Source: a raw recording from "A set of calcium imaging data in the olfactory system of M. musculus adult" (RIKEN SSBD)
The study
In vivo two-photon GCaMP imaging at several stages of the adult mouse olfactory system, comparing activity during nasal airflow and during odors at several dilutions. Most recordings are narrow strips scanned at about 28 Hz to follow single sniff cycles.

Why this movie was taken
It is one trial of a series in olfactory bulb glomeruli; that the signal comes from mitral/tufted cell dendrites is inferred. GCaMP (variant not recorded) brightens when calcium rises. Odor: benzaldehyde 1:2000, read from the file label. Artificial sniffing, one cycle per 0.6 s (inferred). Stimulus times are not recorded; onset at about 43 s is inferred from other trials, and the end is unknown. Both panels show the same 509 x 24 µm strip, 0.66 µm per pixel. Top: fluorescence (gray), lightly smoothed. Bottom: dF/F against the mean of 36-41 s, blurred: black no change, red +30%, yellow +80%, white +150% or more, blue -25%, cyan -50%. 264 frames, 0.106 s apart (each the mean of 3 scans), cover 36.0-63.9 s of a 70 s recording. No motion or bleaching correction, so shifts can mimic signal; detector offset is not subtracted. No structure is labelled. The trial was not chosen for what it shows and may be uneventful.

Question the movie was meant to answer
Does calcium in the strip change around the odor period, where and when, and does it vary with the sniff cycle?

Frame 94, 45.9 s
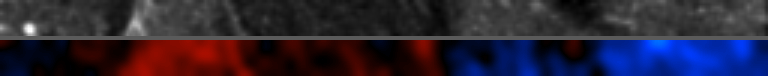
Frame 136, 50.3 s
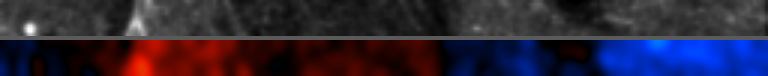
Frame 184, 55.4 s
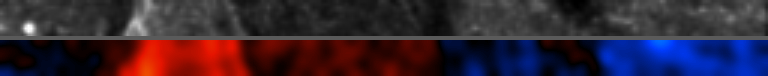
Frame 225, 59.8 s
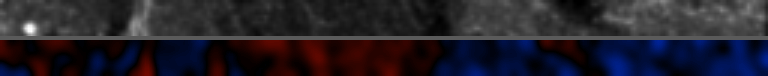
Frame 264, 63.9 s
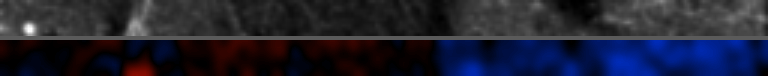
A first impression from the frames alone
Suppression releases about two seconds before the neighbouring excitation ends. In the frames, the bright neuropil goes from about 18% below its pre-odor mean to 13% above between 55.5 and 55.8 s. The smaller territory still peaks near 30% at 55.8 s and 27% at 57.1 s, and subsides only by about 58-59 s. If the excited glomerulus, or glomeruli sharing its time course, drove lateral inhibition of the bright one, suppression should outlast odor in the same way. Inference: suppression has a separate source. Candidates are local inhibition with a higher concentration threshold, odorant directly reducing activity of this glomerulus's receptor neurons, or reduced airflow drive while the odor line is open. The last is plausible because increased airflow strongly excites this neuropil in another trial.

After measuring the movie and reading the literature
Suppressed glomerulus recovers before its excited neighbour settles
In the one odor trial available, a bright smell-processing region silenced during benzaldehyde recovered and overshot within a single artificial sniff, at the moment the odor probably stopped, while an excited region in the same strip stayed elevated for about three more sniffs.

The cause of this effect could not be tested: no odor repeat, dilution series, solvent trial or airflow record was available. What follows is one event in 1 of 1 odor trial.

Two territories respond to benzaldehyde in opposite directions and end at different times. The bright right-hand neuropil falls to about 30% below baseline and loses most of its sniff rhythm. It returns in one inhalation, from -28% at 55.5 s to +19% at 55.8 s, and overshoots to +36%. The excited territory keeps its level on that sniff, peaking at 61% as on the sniff before, and nears its pre-odor range by about 58.5 s, later by a laxer threshold. Half-recovery differs by 2.2 s whatever gamma, baseline, dark level or region placement is used, and in the colour panel. All 11 suppressed tiles release by 55.63 s; 7 of 8 excited tiles end after 57.7 s. Frame averaging blurs timing by about 0.1 s, so processing did not make the lag. The first reader's observation stands.

Onset is the reverse: excitation begins on the first odor-period sniff, suppression on the second. In the airflow trial all territories fall together near 56 s, so stimulus delivery probably ends near 55.4 s. On that inference suppression ends with the stimulus, and the excitation lingers.

Inhibition that follows the excited territory's level at a fixed gain does not fit. That is narrower than the first reader's conclusion. Lateral inhibition from unseen glomeruli, inhibition needing high odor concentration, adapting inhibition and direct odorant action on receptor neurons remain open. Reduced airflow is less likely but not excluded: its main counter-evidence, a barely suppressed gap, comes from a dim region.

Several results go against a simple residual-odor account. The excited territory's transients are small on three of four tail sniffs. Its sniff phase moves back by about 60 ms at release, though about half of that is shared by other territories. The dark zone stays raised to the end, and the left territory rises only after release. A common post-odor drive may contribute; scaled from the airflow trial, it explains less than half of the tail.

The nearest paper I opened, PMC8059884, shows suppressed glomeruli and slow returns after odor offset; PMC3578271 shows rapid resumption with rebound in odor-inhibited neurons. What remains is the paired release timing in one strip, which I did not find in the passages read. The likely source paper could not be opened and may plot it. This is a new example of known behaviour, to be checked across dilutions and solvent-only trials.

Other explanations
1. Common post-odor drive (about 20% as main cause, likely contributor). For: R, M and the gap overshoot together, all settle by about 58-59 s, E's phase shifts toward its pre-odor value, tail transients are small. Against: in 55.6-57.4 s E stands 33 points above its later level, R 17, M about 6; airflow onset gains were about 80 (E), 96 (R), 56 (M), so an airflow rise matching R explains less than half of E's tail (my arithmetic, assumes linear scaling).
2. Lower airflow while the odor line is open (about 12%). For: R and M are strongly airflow-driven; after airflow ends R sits near -43% with weak sniff modulation. Against, weakly: the gap is only -5% though its airflow gain is about 79, but it is dim and may hold blurred light; M falls only 10%; a larger R sniff precedes suppression. Needs solvent trials.
3. Lateral inhibition tracking E (about 8%). Against: E's level is maintained at release. For: E's release-sniff transient is smaller. The edge signal (x 415-435) is unlikely as driver: it peaks at 145% near 44.0 s and falls to about 25% by 47 s while R stays suppressed, though it too recovers at 57.85 s.
4. Imaging or processing artefact (under 3%). Drift is gradual and within 1 displayed px. Averaging of 3 scans limits timing to about 0.1 s and cannot make a 2 s lag; spatial blur could mix neighbours but E and R are far apart; gamma, baseline and dark-level choices change depth (-22 to -30%) but not timing. The 24 µm strip hides any source outside it, and the excerpt hides activity before 36 s and after 63.9 s. Common residual phase in R and E during odor (0.14 and 0.12) could reflect shared out-of-focus light.
5. Indicator decay in E (under 5%). Against: renewed 40-point rise at 57.1 s; falls of about 35 points within 0.3 s.

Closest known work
NEAREST: PMC8059884 (opened in part). Same: mitral/tufted glomeruli, minority suppression (7.2% of glomerulus-odor pairs purely suppressed in glutamate), some increases that return slowly after offset; suppressive calcium responses nearly always come with reduced glutamate. What is left: a within-strip timing comparison of suppression release against a neighbour's slow end, in one trial; not found in the passages read.
PMC3578271 (opened): odor-inhibited juxtaglomerular neurons resume firing rapidly at odor end, 4 of 7 with rebound. Same kinetics, other cell class, no neighbour comparison.
PMC11908152 (opened): suppression and excitation in mitral/tufted glomeruli across concentrations; lateral-inhibition model without temporal dynamics.
PMC8578712 (opened): MT suppression persists under GABA-B block and vanishes under APV+NBQX, which also reduced excitation; no offset comparison in passages read.
PMC7335155 (opened): antagonism between odors in receptor neurons; mixtures, not timing.
PMC13116878 (opened): airflow contributes to basal glomerular activity.
PMC10904487 (opened): searched words had no match.
Inagaki 2020: seen only as a citation in PMC8059884, not opened.

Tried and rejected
Motion or focus step at 55.6 s, repeated frames: not found. Saturation: 0.04% of pixels. Gamma, dark level, baseline window and region placement as the source of the lag: rejected. Detector offset itself is unknown, so true dF/F depth is not established. Indicator decay: rejected. R at a measurement floor: unlikely, since R reaches about -43% in the airflow trial. Column resampling gave a zero-width interval because columns switch on the same frame; it is not a test of repeatability. A clean phase reset confined to E: not supported. Off-times of tiles x 255-405 in a check are not used, because most of them do not fall back in the window.

